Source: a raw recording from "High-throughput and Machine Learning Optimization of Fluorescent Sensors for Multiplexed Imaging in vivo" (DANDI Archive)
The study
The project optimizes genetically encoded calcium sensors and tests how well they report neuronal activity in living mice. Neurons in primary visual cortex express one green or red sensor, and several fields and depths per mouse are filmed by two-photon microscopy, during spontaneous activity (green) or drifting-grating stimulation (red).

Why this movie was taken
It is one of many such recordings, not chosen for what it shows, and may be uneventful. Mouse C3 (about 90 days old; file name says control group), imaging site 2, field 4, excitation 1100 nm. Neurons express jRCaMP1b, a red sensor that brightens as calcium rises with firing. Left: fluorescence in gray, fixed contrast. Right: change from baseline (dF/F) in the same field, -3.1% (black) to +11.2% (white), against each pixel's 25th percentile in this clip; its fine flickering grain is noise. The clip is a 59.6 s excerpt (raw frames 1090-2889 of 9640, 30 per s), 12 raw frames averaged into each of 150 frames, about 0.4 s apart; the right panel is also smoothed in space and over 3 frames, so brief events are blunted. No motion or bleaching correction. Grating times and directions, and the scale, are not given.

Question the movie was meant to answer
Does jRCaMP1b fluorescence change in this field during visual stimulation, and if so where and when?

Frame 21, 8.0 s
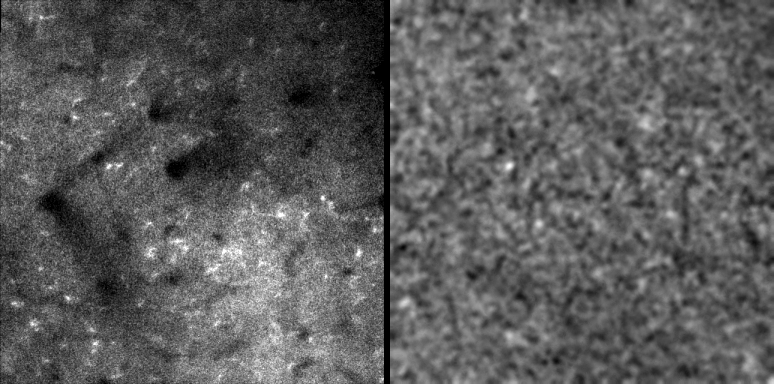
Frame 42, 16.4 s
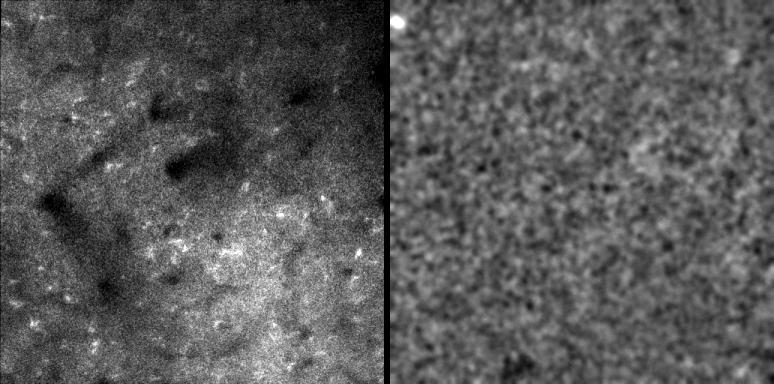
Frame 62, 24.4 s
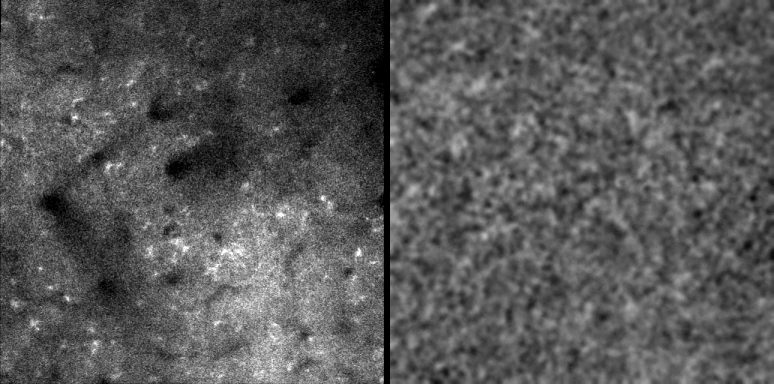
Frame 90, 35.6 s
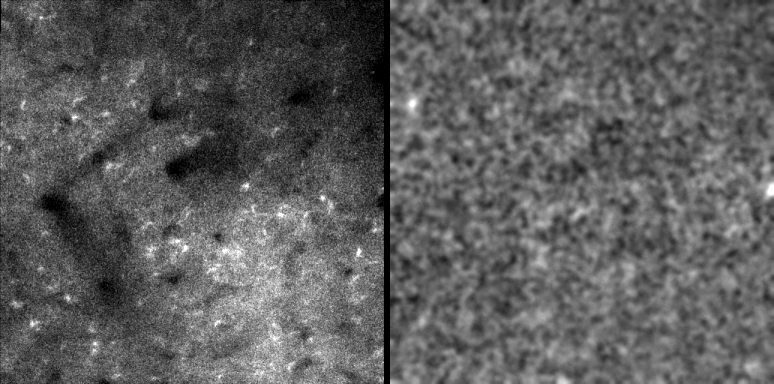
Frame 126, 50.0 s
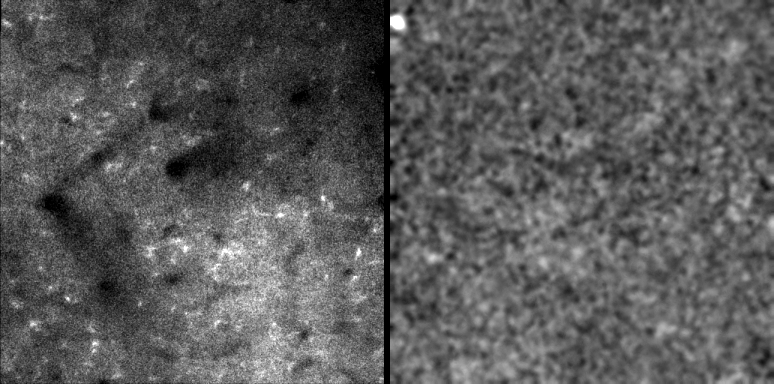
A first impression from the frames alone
Several separate structures repeat exactly four swings (32 s) apart, each in a different pair of swings. The notes report a 32 s recurrence only for the corner structure (16-20 s and 48-52 s). Comparing positions across the sheets suggests two more. The pale ring beyond the vessels, bright at 8-12 s, has a bright patch at the same place at 42.4 s. A small spot on the side edge, bright at 25.2-27.2 s, is bright again at 56.0-59.6 s. The pairs are therefore swings 2/6, 3/7 and 4/8. Inference: if eight directions were shown in a fixed order, four presentations apart would be opposite directions of one orientation, so these could be cells or dendrites tuned to three different orientations. Not everything fits: the soft patch near the upper vessels at 24-28 s does not clearly return at 56-59 s, and the edge spot is cut by the border. With many specks available, some matches could arise by chance.

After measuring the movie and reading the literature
Brain spots brighten again every fourth visual stimulus
In a mouse's visual cortex, three small spots each brightened during one moving-stripe stimulus and again four stimuli (32 s) later, as expected if they are tuned to stripe orientation and the stimuli come in a fixed order.

Neurons in mouse primary visual cortex commonly prefer one stripe orientation, and many respond to both directions of movement along it (established knowledge). If gratings step through eight directions in fixed order, such a cell should light up twice per round, four presentations apart.

What cannot be tested comes first. There is no stimulus log, and a 60 s clip never contains a 64 s repeat, so opposite directions cannot be told from four orientations simply repeated. A test of consecutive 45-degree steps was inconclusive: that order fits best in 4 of 6 movies and worst in one. Whether the spots are cells or dendrites is also unknown.

What is seen: all three named sites recur four swings apart, in pairs 2/6, 3/7 and 4/8. Against each swing's preceding blank, the corner and left edge are strong (z 6 to 12); the ring's return is marginal (z 2.3). Other sites break the rule: a right-edge structure fires in swings 1, 5, 7 and 8 and once in a blank, a soft patch fires once, and the left edge's second brightening starts before its stimulus.

Hand-picked spots can mislead, so I compared whole-field maps across all stimulus pairs, with the corner masked and borders trimmed. Mean similarity is highest at four stimuli apart in 6 of 6 movies: three fields of this mouse and three of a jRGECO1a mouse. Permutation p is 0.0095 to 0.019 in each, and blanks treated alike show nothing. Individually, 13 of 18 such pairs exceed every other pair, but only 1 of 3 in this movie. Second-best responses of local maxima fall four stimuli away more often than chance in 6 of 6 movies, by 1.6 to 2.7 times (11 of 30 here, chance 5.0). Yet only 4 of 30 maxima here have a clear partner response. An earlier, larger count was inflated by clipping and is withdrawn. Weaker versions of the test were confounded by detrending or shared blanks, and some were not significant.

Averaging and smoothing act over about a second and cannot make a 32 s recurrence; lateral drift is at most 0.1 px.

The published protocol for these sensors is 4 s gray, 4 s grating, eight directions, five trials, 320 s, and this recording lasts 321 s. That makes opposite directions the likeliest reading, at about 80%. Orientation-tuned responses with these sensors were described in PMC4846379 and, for jRGECO1a, in PMC6181368. The observation is real, the reading partly shown, and the biology textbook; what remains is a practical way to recover stimulus recurrence missing from the files.

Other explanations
1) Chance matching: about 3% for the population effect (6 of 6 movies; 0.0095 is the smallest p reachable with seven stimuli), but possible for the ring's return (z 2.3). 2) Four orientations repeated every 32 s: about 15-20%, not excluded by pixels; only the published 8 x 5 protocol argues against it. 3) Motion, focus or edge artefact: about 3%; drift at most 0.1 px, effect survives trimming and masking. Two of three named sites touch the border, so their shape is unknown; focus was not measured. 4) Field-wide swing or stimulus light leak: about 1% for local pairs since it is divided out; origin of the 3% swing not settled. 5) Spontaneous activity: explains some right-edge events and possibly the early left-edge start, not the lag-4 excess. 6) Randomised order: about 2%. 7) Processing: 12-frame averaging, 3-frame running mean and smoothing act over about 1.2 s and cannot create a 32 s recurrence; the excerpt limits pairs to one per site; the 25th-percentile baseline and clipping affect only the right panel, and the key tests used the left panel and local blanks.

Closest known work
PMC4846379 (opened), the nearest: same sensors, V1, responses stable across trials and tuned to orientation, matching timing; differs in segmented cells, known directions, other animals. PMC6181368 (opened): jRGECO1a transgenic mice, eight directions, tuned cells. PMC4338011 (abstract opening only): anesthesia lowers direction but not orientation selectivity; state of these mice not stated. Left as new: only the log-free recovery of the four-step recurrence in these files.

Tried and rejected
Retracted: the counts 1280/2906, 1029/2437 and 992/1992 from a check, because clipping at z 8 made plateaus count as many maxima; unclipped recount in a check gives 1.6-2.5 times chance, not 2.5-3. Median-baseline maps with detrending were ambiguous (lag-4 p 0.02-0.16), as detrending shapes correlation with lag. Averaging blanks on both sides inflated lag 1 because neighbours share a blank; in that version strong-event recurrence was not significant in the two other C3 movies (p 0.54, 0.28) and the main movie had only 2 interior events. The grating-clock test is only approximate: best-fit field onset is 4.7-4.9 s modulo 8 in 5 of 6 movies but 3.9 s in one, against 4.0 s plus an unknown response delay. Focus drift and 64 s folding could not be tested.

